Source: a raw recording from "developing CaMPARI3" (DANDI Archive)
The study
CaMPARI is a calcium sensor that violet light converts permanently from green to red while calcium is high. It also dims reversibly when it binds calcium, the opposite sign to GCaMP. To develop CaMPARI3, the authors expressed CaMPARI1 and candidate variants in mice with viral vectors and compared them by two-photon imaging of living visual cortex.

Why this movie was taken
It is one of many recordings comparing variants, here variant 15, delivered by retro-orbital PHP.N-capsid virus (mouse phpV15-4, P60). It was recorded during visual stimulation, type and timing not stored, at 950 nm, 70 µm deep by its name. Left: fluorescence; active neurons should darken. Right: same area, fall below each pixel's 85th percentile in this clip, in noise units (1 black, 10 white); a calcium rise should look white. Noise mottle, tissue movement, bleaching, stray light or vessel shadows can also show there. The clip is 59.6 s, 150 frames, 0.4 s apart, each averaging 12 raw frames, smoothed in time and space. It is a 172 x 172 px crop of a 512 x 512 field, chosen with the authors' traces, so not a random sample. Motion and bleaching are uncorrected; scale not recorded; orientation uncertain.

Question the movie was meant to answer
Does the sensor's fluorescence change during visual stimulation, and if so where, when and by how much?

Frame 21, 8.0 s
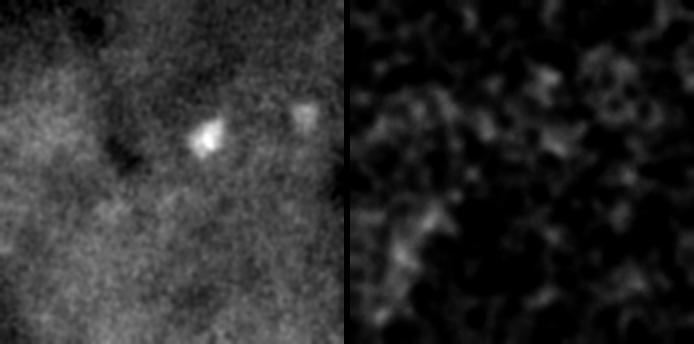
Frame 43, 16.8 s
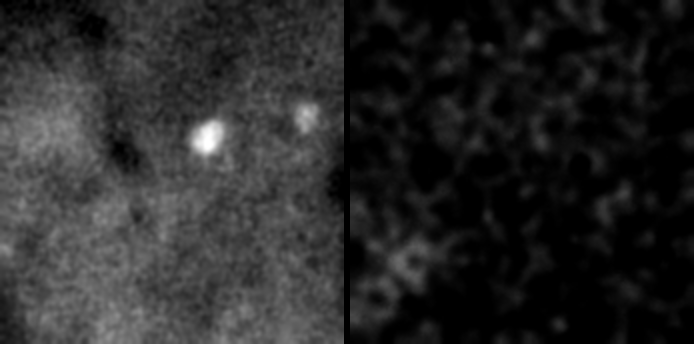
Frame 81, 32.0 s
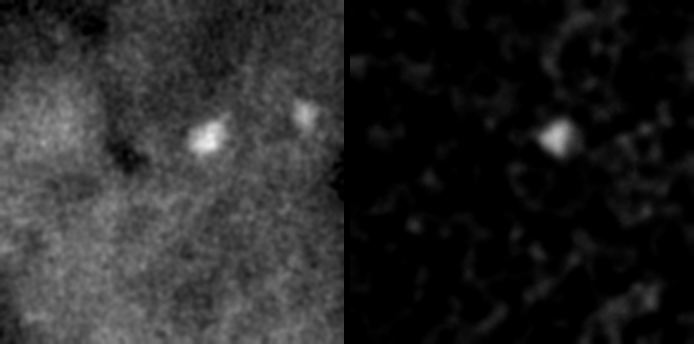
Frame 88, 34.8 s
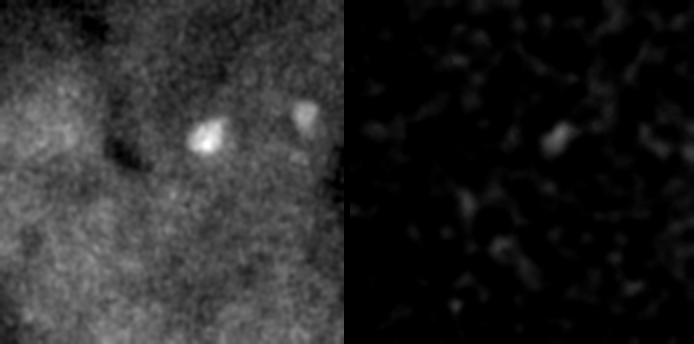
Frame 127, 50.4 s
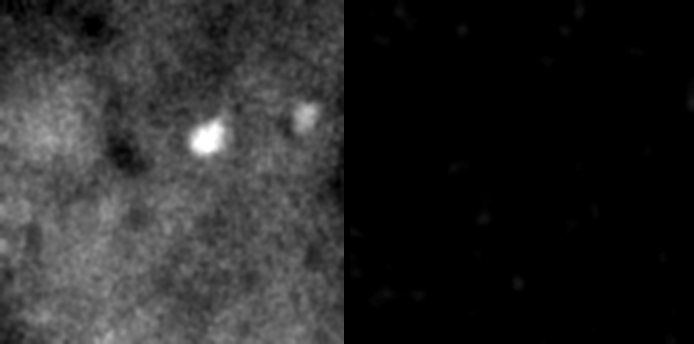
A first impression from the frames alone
A cell-like spot almost invisible at rest is revealed only by its 14% dimming. Seen: the patch dims alone from about 25.6 s, is lowest at 27.6 s and is back by about 31 s, against about 2% in surrounding tissue, and a weaker event of about 8% recurs on the spot at 43.2 s. It has no distinct bright body in the fluorescence panel. Inference: a weakly labelled neuron blended into the surrounding glow would be missed when cells are picked by brightness, and because background dilutes it, its true fractional change is probably larger than 14%. It lies clear of the gap's tip, which weakens a moving vessel edge.

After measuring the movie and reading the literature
Faint cell fades into background when it dims
In one recording from a mouse brain carrying a calcium sensor that darkens with activity, one cell-sized spot only slightly brighter than its surroundings faded into them for about five seconds, as expected of a faintly labelled active neuron, although what the spot is was not tested.

What cannot be tested comes first: there is no soma marker, vessel dye, z-stack or stimulus record, so cell type, cause and link to vision are inference. One test went against the reader. A simple brightness detector does find the spot, sixth of 98 candidates, so this cell would not necessarily be missed.

CaMPARI darkens when calcium rises, so an active neuron should fade. The dimming itself is real. One patch falls 17% below its own 85th percentile while its ring falls about 3%. Relative to the ring the dip is 13%, starting near 25.6 s and over by about 31 s. It is the deepest local dip in the crop; the largest local brightening is about 8%. The lost light forms a compact 17 x 14 px body, like the bright soma's dimming footprint in area.

The cell is faint, not invisible. At rest a small bright body stands 13-15% above its surroundings. In the event it loses 94-99% of that excess. Picking the lowest frames inflates such ratios: unresponsive spots give 15-70%. In the fixed event window, however, 14 of 14 unresponsive bright spots lost at most 8.7 units against 37.7 here; only the known bright soma lost a similar amount. This fits the reader's idea that background dilutes the percentage, but the true change stays unknown because pedestal and neuropil are unknown.

Recurrence is supported but weak. Dips of 5-7% occur near 4.8, 43.6 and 52.8 s, none exceptional alone. Outside the main event the spot's halves covary above the 99th percentile of controls, though one of the two splits does not beat the highest control. Removing the field mean leaves this unchanged.

Lateral shift never exceeds 0.1 px. Image contrast dips slightly during the event but does not track the spot. The spot lies about 30 px from the dark gap and ignores its area. Averaging and smoothing cannot make a 5 s local dip, but the excerpt was chosen for a clear dip, so it says nothing about frequency.

A weakly labelled neuron with a calcium rise is best, at about 85%, for this one spot. No convincing case appeared in five other movies; two candidates in one were near noise.

No CaMPARI3 paper was found. Dimming of V1 neurons with CaMPARI1 at 950 nm, median about -10%, is published (PMC9871923), as is activity-based detection of cells below median brightness (PMC5661356). What remains is a single clean example.

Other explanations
1) Dendrite, neuropil or another cell type such as an astrocyte at this spot, about 10%: the compact footprint and resting body favour a soma; identity is untested. 2) Vessel edge, capillary or passing dark object, about 3%: the spot is about 30 px from the gap, bright at rest, and gap area does not covary with it (r=0.03); no vessel dye. 3) Tissue movement, about 2%: lateral shift at most 0.1 px, 0-0.05 at the event, while 8 px would be needed for 8%. Axial: static-structure contrast was 0.990 in the event vs 1.029 in quiet frames (sd 0.041), a small change in the direction of defocus, but it does not track the patch over the movie (r=-0.01) and 14 other spots kept their contrast. 4) Noise, bleaching or display: excluded for event 1 (depth, sign control, recovery), not for each weak event. 5) Processing: the 0.4 s smoothing, 12-frame averaging and 1 px blur cannot create a 5 s, 17 x 14 px local dip in the left panel. The excerpt was chosen for a clear dip in the authors' traces, so it inflates how strong or common such events look, and the same excerpt limits recurrence to 60 s.

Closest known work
Nearest: PMC9871923 (opened, passages read): dynamic CaMPARI1/2 recording in mouse V1 at 950 nm; some neurons dim during gratings, median peak response -0.105 for CaMPARI1; cell bodies segmented semi-automatically. Same sign, wavelength and size of response; no faint soma fading into background in the passages read. PMC5661356, ABLE (opened): activity-based segmentation finds cells with resting fluorescence from below the video median to just below saturation; same general point, positive-going example data. PMC6202339 (opened): CaMPARI2 calcium responses in mouse V1; different version. PMC7815594 (opened): non-negativity assumptions miss negative deviations; about inhibited neurons. PMC10570384 (opened): CaMPARI photoconversion mapping with PHP.N virus. Fosque 2015 not found by search. Left as new: only this single example, in variant 15, of a faint body losing nearly all its contrast.

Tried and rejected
Claim that brightness picking would miss the cell: came out against, rank 6 of 98 and 6 of 119. Vessel-gap coupling: r=0.03. Registration: no movement large enough. First correlation map without event 1: not used, because it includes the seed disk's own noise; replaced by separated halves with a field null. The 43 s dip as stand-alone proof of recurrence: rejected, within field extremes. Weak dips as field-wide dimming: rejected, r=-0.01 with the field mean outside event 1 and the 43.6 s dip comes when the field is 2.6% bright. Two faint spots in rec_15979547 as replicates: rejected. First comparison script failed, rerun as a check.

